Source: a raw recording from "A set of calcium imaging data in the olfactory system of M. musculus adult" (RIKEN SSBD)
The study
Two-photon GCaMP imaging of olfactory sensory neurons and mitral/tufted cells in living adult mice under controlled nasal airflow. Trials vary airflow rate, odor, dilution, and periodic versus continuous airflow.

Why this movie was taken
It is one trial of a concentration series with butyric acid and 'Hex' (hexanoic acid or hexanal), here Hex 1:300; odor and dilution are inferred from the file label. The mouse is tracheotomized, with artificial sniffing at one cycle per 0.6 s (inferred). GCaMP3 reports calcium in olfactory bulb mitral/tufted cells (dendrites in glomeruli, inferred). Both panels show the same 509 x 24 µm strip, 0.66 µm per pixel. Top: gray fluorescence, fixed contrast, lightly smoothed. Bottom: dF/F against the 48-53 s mean, 4 µm blur: black no change, red +30%, yellow +80%, white +150% or more (clipped), blue -25%, cyan -50%. The 207 frames, 0.106 s apart, each average 3 scans and cover 48.0-69.8 s of a 73 s recording. Odor times were not recorded; onset near 55 s is inferred from sampled trials of the series. There is no motion or bleaching correction, and detector offset is not subtracted.

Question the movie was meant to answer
Does the calcium signal change during this odor trial and, if so, where along the strip, when, in which direction, and with any relation to the sniff cycle?

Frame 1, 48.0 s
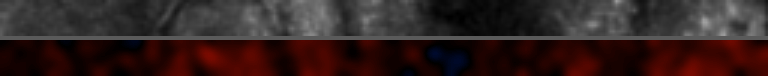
The strip crosses the mouse olfactory bulb, where mitral and tufted cells, the bulb's output neurons, carry GCaMP3. Each typically sends its main dendrite into one glomerulus, a ball of neuropil where axons of sensory neurons sharing one odorant receptor release glutamate. That excitation opens calcium entry in the dendrites and GCaMP3 brightens; local inhibitory interneurons can lower the signal. In other studies, sensory neurons also respond to air pressure, so airflow alone can drive the bulb rhythmically. Here artificial sniffing through the tracheotomized animal's nose sets that rhythm, and the trial asks which glomeruli a dilute 'Hex' odor recruits or suppresses, and whether they follow each sniff.

The neurons are now probably in their pre-odor state, about 7 s before the inferred onset. Resting GCaMP3 shows several neuropil patches, probably glomerular dendrites, separated by a wide dim gap that may be a vessel shadow or sparsely labelled tissue. Calcium sits slightly above its baseline mean, by roughly 5–10%, in the patches left of centre and at the right end. This broad, weak elevation could be one phase of airflow-driven activity, though a single frame cannot separate that from spontaneous activity or slow drift. The dim gap shows no real change: its small patch of decrease is only a few percent and within noise.

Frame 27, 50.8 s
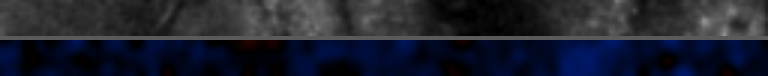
The mitral and tufted cells are still in their pre-odor state, but their calcium already rises and falls about once per sniff. Most patches peak near 48.6, 49.2, 49.8 and 50.4 s and dip near 48.3, 49.0, 49.5, 50.2 and 50.8 s, swinging about 4–9% either side of baseline. The roughly 0.6 s spacing matches the inferred artificial sniff, so pulsed airflow probably drives sensory neurons on each cycle, as clean-air inhalation alone can modulate bulb neurons in other mice [PMC6597857]. The animal breathes through its trachea, so its own breathing does not move air through the nose.

The patches do not move entirely together. The right-end cells lead the others by about 0.1 s, which is why they are already high at 48.5 s and falling at 49.9 s. Glomeruli may differ in airflow timing, and the lead argues against shared brightness noise alone. The tissue hardly shifts sideways with the rhythm, though a focus change on each sniff cannot be excluded. No patch holds a lasting change, so there is no sign of an odor response yet.

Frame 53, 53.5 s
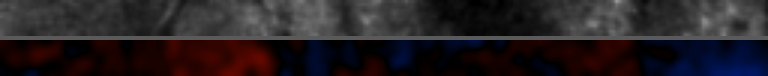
The mitral and tufted cells remain in their pre-odor state, and their calcium keeps pulsing with each sniff. Highs come near 51.0, 51.6, 52.2, 52.8 and 53.3–53.4 s and lows near 51.3, 51.9, 52.5 and 53.1 s, about 0.6 s apart and still only about 4–9% from baseline. With nine cycles now at this spacing, airflow locking is well supported, although sniff-timed focus movement could add to it.

The right-end cells again run about 0.1 s ahead, so at 53.5 s they have already dropped below baseline while most other patches are only starting to fall. The opposite signs at that moment therefore reflect different phases of one rhythm rather than opposite responses.

The cells between the left end and the bright patch left of centre add something of their own, rising to about 10% at 53.3–53.5 s, more than in their earlier cycles. Their rise stops sharply at the bright patch, as one glomerulus's dendrites might. It is brief and comes before the inferred onset, so it is probably spontaneous or airflow-driven and not yet an odor response.

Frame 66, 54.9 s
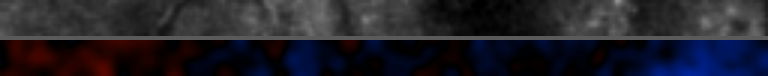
The mitral and tufted cells still show no lasting odor response just before the inferred onset; their calcium continues its sniff-by-sniff rhythm around baseline. The brief rise between the left end and the bright patch left of centre is gone by about 53.7–53.8 s, a decay of several hundred milliseconds that fits real dendritic calcium.

The other swings belong to the 0.6 s cycle. Most of the strip goes from below baseline at 53.7 s to about 5–8% above it at 53.9–54.0 s, falls by 54.3 s and rises again by 54.6–54.7 s. The patch right of the dim gap is somewhat stronger than usual in that last cycle, reaching about 12% before returning to baseline at 54.9 s. GCaMP3 can fall noticeably within 0.2–0.3 s, so calcium following each airflow pulse could produce these swings, with some contribution from movement through focus.

At 54.9 s the left end is mildly raised and the right end about 9% low, the usual low point of its slightly earlier cycle. Both are within the earlier range.

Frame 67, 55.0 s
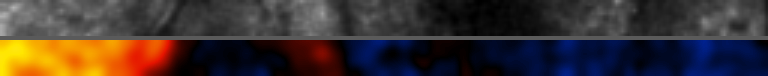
The mitral and tufted cells at the left end of the strip have abruptly switched to strong excitation, the first candidate odor response. Within about 0.1 s their calcium climbs from the mild rise at 54.9 s to roughly 50–80% above baseline, well beyond any earlier fluctuation. The timing matches the inferred onset, so odor carried in by one sniff has probably made sensory axons release glutamate together, opening calcium entry across the dendritic tufts.

The rise fills about 115 µm, from the edge of the field to a sharp border near a dark line in the resting tissue. Adult mouse glomeruli have a median effective diameter near 78 µm [PMC12686850], so this is probably two or more neighbours, though one large glomerulus is possible. The fluorescence itself brightens across this territory while other patches stay near or slightly below baseline, which argues against movement or shared brightness noise.

The bright patch left of centre gains only about 8%, no more than its earlier sniff peaks. The decreases of about 5–8% on the right fall close to the usual low of the airflow rhythm, so they do not yet show inhibition. Later sniffs must show whether the rise lasts.

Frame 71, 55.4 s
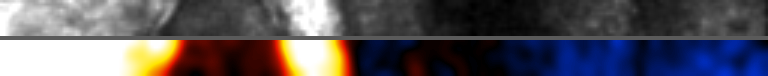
The odor response is now established, and it recruits a second glomerular territory. The left-end dendrites pass +100% by 55.1 s and reach about +180% by 55.3 s. The territory left of centre, about 40 µm wide, follows roughly 0.1 s later, near +55% at 55.1 s, +100% at 55.2 s and +130% or more by 55.4 s. Its weak rise at 55.0 s was therefore probably the foot of this response. The lag could reflect receptors with lower sensitivity or slower odor access, but it is only about one frame.

Both rises fit within one 0.6 s sniff and slow after 55.2–55.3 s, as expected if one volley of sensory input drives calcium entry and GCaMP3 then integrates it. The cells between the two territories rise less than 10%, perhaps partly from their neighbours' out-of-focus light.

The right-hand patches behave differently. By 55.4 s the cells right of the dim gap and at the right end have sunk to about −12%, lower than at any earlier sniff, and the airflow-linked high due near 55.2 s is missing. The cells left of the gap are also slightly low. This is the first hint that the odor suppresses some glomeruli, through inhibition or reduced glutamate release, but it must last beyond one sniff.

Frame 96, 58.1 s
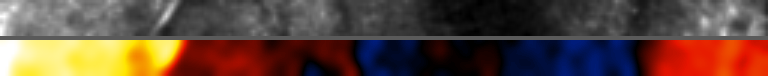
The recruited glomerular territories now part ways, and the sniff rhythm shows through the odor response. The left-end dendrites peak near +200% at 55.6 s, then step down with each sniff: about +180% at 56.3 s, +160% at 56.9 s, +130% at 57.4 s and +110% at 58.1 s, with dips of 25–60% between. Each inhaled volley probably renews glutamate release while adaptation or inhibition lowers the total. The territory left of centre is transient: after two peaks near +130% at 55.4 and 55.9 s it falls to about +65% at 56.3 s, +35% at 57.2 s and near baseline at 58.1 s. Its drive probably faded while odor was still present, through receptor adaptation, presynaptic inhibition of the axons or local interneurons.

The right-end cells reverse their dip and are recruited sniff by sniff, peaking near +20%, +29%, +31% and +35% from 56.3 to 58.1 s and falling close to baseline between peaks.

The cells right of the dim gap stay about 4–12% low through every sniff since onset, and those left of the gap about 3–8% low with their rhythm flattened, while the gap itself does not change. A decrease this steady, with borders at the neighbouring patches, makes odor-evoked suppression likely. In other mice such suppression usually goes with reduced glutamate input [PMC8059884], so lateral inhibition is not the only candidate.

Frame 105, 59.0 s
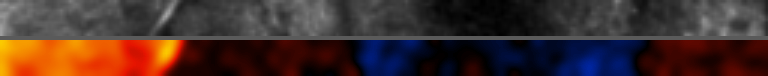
The left-end and right-end territories keep rising and falling together with each sniff. The left-end dendrites fall from about +105% to +65% at 58.4 s, recover to roughly +90% at 58.6–58.7 s, then drop to about +50% at 59.0 s. The right-end cells follow the same course: about +33%, +9%, +34%, +7%. The two lows are 0.6 s apart, one artificial sniff, so glutamate release probably surges and lapses each cycle. The left-end peaks and lows both keep sinking, while the right end holds its peaks, so adaptation is probably stronger at the left.

The right end loses most of its signal within about 0.3 s, fast for GCaMP3, so sniff-timed tissue movement may add to the swing. Most of it still looks like calcium, because it is far larger than the pre-odor rhythm in the same cells.

The territory left of centre drifts down from about +10–15% to +5% and does not join these surges, so its strong response has ended. The cells flanking the dim gap remain below baseline throughout, about 5–7% on its left and 1–12% on its right, continuing the suppression that began at onset.

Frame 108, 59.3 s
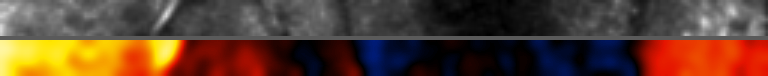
The left-end and right-end dendrites take up calcium together again, another rise on the sniff rhythm. From the low at 59.0 s, the left-end territory climbs from about +50% to +75% and the right-end cells from +7% to about +36%, in both cases fastest between 59.1 and 59.2 s and slower after. This peak comes about 0.6 s after the last, so another inhaled volley probably made sensory axons release glutamate in both places.

The left-end peak is lower than the one before, while the right-end cells slightly exceed their earlier highs, so the two territories adapt differently: one is fading and the other still building. The right-end neuropil brightens in place around a fixed dark spot, so calcium probably dominates this upswing, though movement may still contribute.

The territory left of centre stays near baseline, and the cells flanking the dim gap stay about 4–9% below it; neither shares the surge at anything like this size, which argues against a common brightness change. Their decrease continues the suppression seen since onset.

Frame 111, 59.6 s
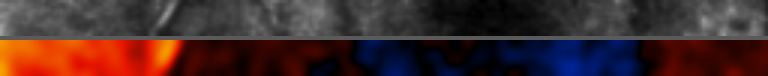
The dendrites at both ends are now in the falling phase of the same sniff cycle, as glutamate release probably lapses between inhalations and calcium is cleared. From 59.3 to 59.6 s the left-end territory declines from about +75% to +40%, and the right-end cells from +36% to roughly +8%. Both reach this low about 0.6 s after the one at 59.0 s, in keeping with sniff locking.

The right-end neuropil dims step by step over 0.3 s around its fixed dark spot, which looks more like calcium decay than a sudden focus shift. The cells right of the dim gap also slip, from about −4% to −9%. They already pulsed weakly with airflow before the odor, so this is probably the remnant of that rhythm riding on their suppressed level, though movement may share in it.

Successive left-end lows are deepening, near +65%, +50% and now +40%, and the peaks between them are sinking too, so excitation is weakening, probably through adaptation.

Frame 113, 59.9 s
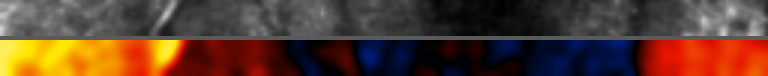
The dendrites at both ends have started another sniff-locked rise, as another volley of glutamate probably arrives from odor-driven sensory axons. From the low at 59.6 s, the left-end territory climbs from about +40% to +55% within 0.1 s and then to nearly +70%, with its outer edge highest. The right-end cells go from about +8% to +22% and then to +36%, their neuropil brightening in place around the same dark spot. These levels come about 0.6 s after the 59.3 s peak, matching the sniff period.

The left-end cells again fall short of their previous peak, near +75%, which supports weakening excitation there. The right-end response holds its strength, so the odor is probably still arriving and the left-end decline is more likely local adaptation than loss of stimulus.

The territory left of centre remains near baseline, and the cells flanking the dim gap stay about 5–11% low. Neither shares the surge, so common brightness noise remains unlikely and the suppression there persists.

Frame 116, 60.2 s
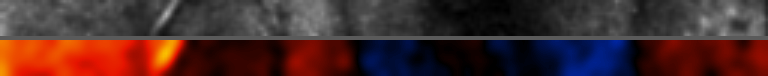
The dendrites at both ends are again in the falling half of the sniff cycle, probably because glutamate release lapses between inhalations. Calcium eases until 60.0 s, then drops faster: by 60.2 s the left-end territory has gone from about +70% to +37%, and the right-end cells from about +36% to +11%. This low again comes close to 0.6 s after the last, so modulation at the sniff period is well supported. The left-end swing shrinks along with its mean level, as expected if each sniff's input is adapting.

The territory left of centre does the opposite, rising step by step from baseline to about +14%. Its cells may follow a later sniff phase, with weak input left after their large transient, though one small rise only modestly exceeds pre-odor fluctuation. The opposite direction argues against uniform dimming, but not against tissue movement. The cells right of the dim gap slip to about −10% and those left of it stay near −5%, so their suppression has now lasted about five seconds.

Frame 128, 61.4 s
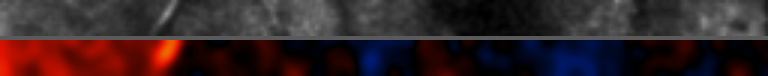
The dendrites at both ends complete two more sniff cycles while their excitation fades, probably because odor is ending or sensory input is adapting. The left-end territory rises to about +60% at 60.5 s, falls to +27% at 60.8 s, recovers only to +45% at 61.1 s and drops to below +20% by 61.4 s. The right-end cells follow: about +38%, +8%, +24%, then baseline. Peaks and lows keep the 0.6 s sniff spacing. The right end had held its peaks for many sniffs, so its sudden weakening at 61.0 s together with the left end suggests that the odor itself is leaving.

The territory left of centre rises again to about +20% at 60.7–60.8 s, when the ends are low, and only to +9% at 61.2 s. A later sniff phase would explain this; sniff-timed movement is an alternative.

The cells right of the dim gap rise from −13% at 60.9 s to about +3% at 61.2 s, then slip to −5%. This comes at the time their airflow-linked high would be due and as excitation wanes at both ends, so they are probably beginning to escape suppression.

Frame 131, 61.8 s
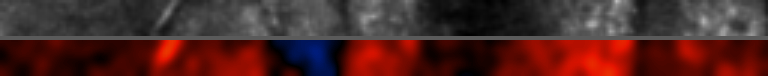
The cells that were suppressed during the odor now rebound above baseline as the left-end excitation collapses. Left-end calcium falls from below +20% to about +6%, without the upswing expected near 61.7 s, so odor-driven glutamate release has probably ended there. Only the slender process at that territory's edge stays clearly raised, near +35%.

The cells right of the dim gap climb from −5% to about +26% by 61.8 s, well above any pre-odor sniff peak, and those left of it from −4% to about +19%. Both groups were low together through the odor and now overshoot together, on the airflow phase at which they used to peak. Release from inhibition, or recovery of suppressed glutamate input, fits this well. Bright puncta stand out more in their neuropil, as brighter dendrites would, and the tissue barely shifts sideways; a focus change could still add a little, since the dim gap also gains several percent.

The cells beside the left-end territory also rise, to about +15%, while the territory left of centre dips to about −6%. That opposite sign argues against one common movement, and the dip may be after-inhibition of a glomerulus that had been strongly excited.

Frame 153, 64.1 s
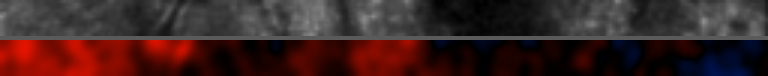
The left-end dendrites have lost their odor excitation, staying near baseline from 62.1 to 62.8 s, so odor-driven glutamate release there has probably ended. Sniff-linked pulses then return and grow, to about +6% at 62.9 s, +17% at 63.6 s and +20% and still rising at 64.1 s. This is larger than the pre-odor airflow rhythm, so residual odor may be adding to airflow drive as the cells recover.

The cells flanking the dim gap repeat their rebound on each sniff. Right of the gap the peaks decline from +26% through +20% at 62.4 s and +17% at 63.0 s to +10% at 63.6 s, reaching baseline by 63.9–64.1 s; those left of it keep peaking near +15–20%. A fading overshoot paced by sniffs fits cells released from suppression while airflow still drives them.

The territory left of centre stays about 5–9% low and nearly without rhythm until 63.3 s, then jumps to +13% at 63.7 s, as if a pause after its strong excitation had ended. The right-end cells pulse too, but their level slides until the lows reach about −11%. The slender process stays raised by 10–20%, but its raised zone shifts and splits, so displacement may explain some of its excitation.

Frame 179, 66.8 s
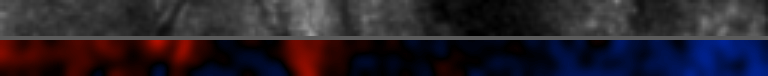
The left-end dendrites and the territory left of centre are driven on every sniff again, though far more weakly than during the main odor response. Left-end peaks run about +26% at 64.2 s, +29% at 64.8 s, +30% at 65.4 s, +27% at 66.0 s and +21% at 66.6 s, with lows of about +6–8% between. The territory left of centre matches them, near +20–30%, and keeps its sharp borders. The peaks are about 0.6 s apart and well above the pre-odor rhythm of under 10%, so odor lingering in the nose or changed excitability probably amplifies the airflow drive, a boost that is now declining.

The cells between the two territories stay near baseline, which argues against common brightness drift or movement of the whole tissue. The cells flanking the dim gap have returned to modest sniff-linked swings, mostly within 10% of baseline, so their rebound is nearly over.

The right-end cells also pulse each sniff but about a shifted level, from near baseline at the peaks to −12% at the lows. Their average is about 5% below where it was before the odor. Weak lasting suppression is possible; focus drift remains plausible for so small a change.

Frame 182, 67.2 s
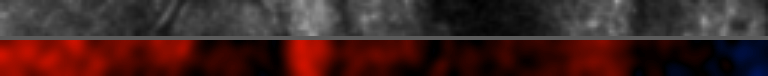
Mitral and tufted cells across most of the strip rise together on the next sniff, most simply another airflow-paced pulse rather than a new odor response. The left-end dendrites go from about +3% at 66.9 s to +8% at 67.0 s and +18% at 67.2 s. The territory left of centre climbs with them, from about +7% to nearly +20%. The cells right of the dim gap go from −5% to about +11%, and the right-end cells from −10% to near baseline at 67.0 s, slightly ahead of the rest as before the odor.

This low and rise continue the 0.6 s series of the preceding seconds, with peaks still sinking sniff by sniff at the left end. The left-end and left-of-centre pulses remain larger than before the odor, so some residual odor drive is plausible. Even the dim gap and the cells between the territories gain a few percent, so a small shared component, such as out-of-focus light or movement, is probably mixed in. The cells right of the gap now behave much as they did before the odor, so their suppression and rebound have passed.

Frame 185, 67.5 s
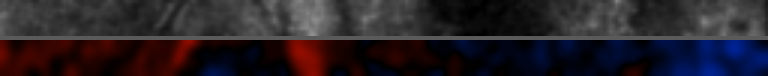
The mitral and tufted cells fall back from their shared rise, completing one sniff cycle. The left-end dendrites decline from about +18% at 67.2 s to +5% by 67.5 s, and the territory left of centre peaks near +21% at 67.3 s and falls to about +12%. This low comes about 0.6 s after the one at 66.9 s, in step with the many cycles before it, so weak airflow or residual-odor drive probably lapses between inhalations.

The right-end cells fall first, from near baseline to about −7% by 67.3 s and −10% by 67.4 s, while both left territories are still high. The cells right of the dim gap follow later, reaching about −3%. The right-end cells also led by about 0.1 s before the odor, so this staggered order is probably their ordinary earlier sniff phase. It argues against uniform dimming, and does not need fresh inhibition to explain it.

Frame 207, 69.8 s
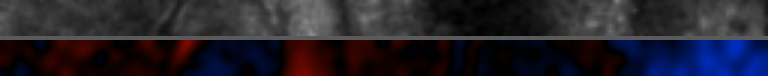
The mitral and tufted cells end close to their pre-odor state, with a sniff-paced rhythm that is still slightly enlarged at the left. The left-end dendrites peak near +14% at 67.8 s, +13% at 68.4 s and +11% at 69.0 and 69.6 s, returning almost to baseline between. The territory left of centre does the same from about +25% down to +15%. Highs come every 0.6 s, one sniff apart, so airflow, perhaps with a fading trace of odor, still drives a little glutamate release on each inhalation.

The cells right of the dim gap also rise on each sniff, by about 7–16%, much like their pre-odor pulses. The right-end cells keep pulsing but between about −1% and −14%, averaging some 7% below their pre-odor level. The drop has a fairly sharp border and the other patches have not dimmed with it, so uniform bleaching is an unlikely cause; lasting weak suppression or a local focus drift could each explain it.

Overall, the strong odor response has ended, while the underlying sniff rhythm continues.

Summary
Sensory axons carrying one receptor type release glutamate into a glomerulus. Calcium then enters mitral and tufted dendrites there and GCaMP3 brightens; inhibitory interneurons can restrain this.

From 48.0 to 54.9 s the dendrites already pulsed about every 0.6 s, within roughly 10% of baseline, probably with airflow. At 55.0 s the left-end territory, about 115 µm wide within the field, was abruptly excited, reaching about +180% by 55.3 s and +200% at 55.6 s. A narrower territory left of centre followed about 0.1 s later, peaked near +130% and fell near baseline by 58.1 s. The left end never settled on a plateau: it declined sniff by sniff, with peaks from about +180% at 56.3 s to +45% at 61.1 s. Right-end cells were recruited late, with sniff peaks growing from +20% at 56.3 s to +35–38% by 58–60.5 s. Cells on both sides of the dim gap were suppressed by about 4–10% from 55.2 to 61 s, then rebounded to about +20–25% at 61.8 s as the odor response ended. Left-end excitation reached baseline by 62.1 s. Sniff pulses at the left end and left of centre then returned at up to +30% (65.4 s) and shrank toward 69.8 s, with the right end mildly depressed.

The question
Yes. Calcium rises strongly at the left end and left of centre (54.9–55.4 s), later and more weakly at the right end (56.3–61.0 s), and falls on both sides of the dim gap (55.2–61 s), rebounding at 61.2–61.8 s. The decrease is small, but it persists through every sniff, stops at patch borders and recurs in the 1:2700 trial of the same strip. Every main patch follows the inferred sniff period, before, during and after the odor, including at the response peak; the right end leads the others by about 0.1 s before odor. No airflow trace confirms absolute phase, and sniff-timed focus movement may add to the swings, though sideways motion is negligible. Attributing the response to 'Hex' rests on inferred timing.

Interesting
1. The two strongly excited territories start almost together, but one fades within about 3 s while the other lasts about 6.5 s. The short-lived one also dips to about −9% and loses its rhythm at 61.7–63.3 s. Receptor adaptation, presynaptic inhibition or local interneurons could differ between them. The difference is clear; its cause is unknown. Repeat trials imaging sensory axons and mitral/tufted dendrites, with GABA-B blockade, would help separate these.

2. The cells flanking the dim gap are held low throughout the odor and overshoot when it ends, pulsing above baseline for several sniffs. Lateral inhibition with rebound is one explanation; in other mice suppressed calcium usually goes with reduced glutamate input [PMC8059884]. Confidence is high for the decrease, low for its cause. Glutamate imaging and blocking GABA receptors would distinguish these. The cells right of the gap are strongly excited in the butyric acid 1:100 trial, so they are not simply unresponsive.

3. After the odor, sniff pulses at the left end and left of centre are about twice as large as before it, then shrink. At the left end this does not recur at the weaker 1:2700 dilution, so lingering odor is plausible there. Confidence is moderate. Odor-free trials and an odor-sensor trace would test it.

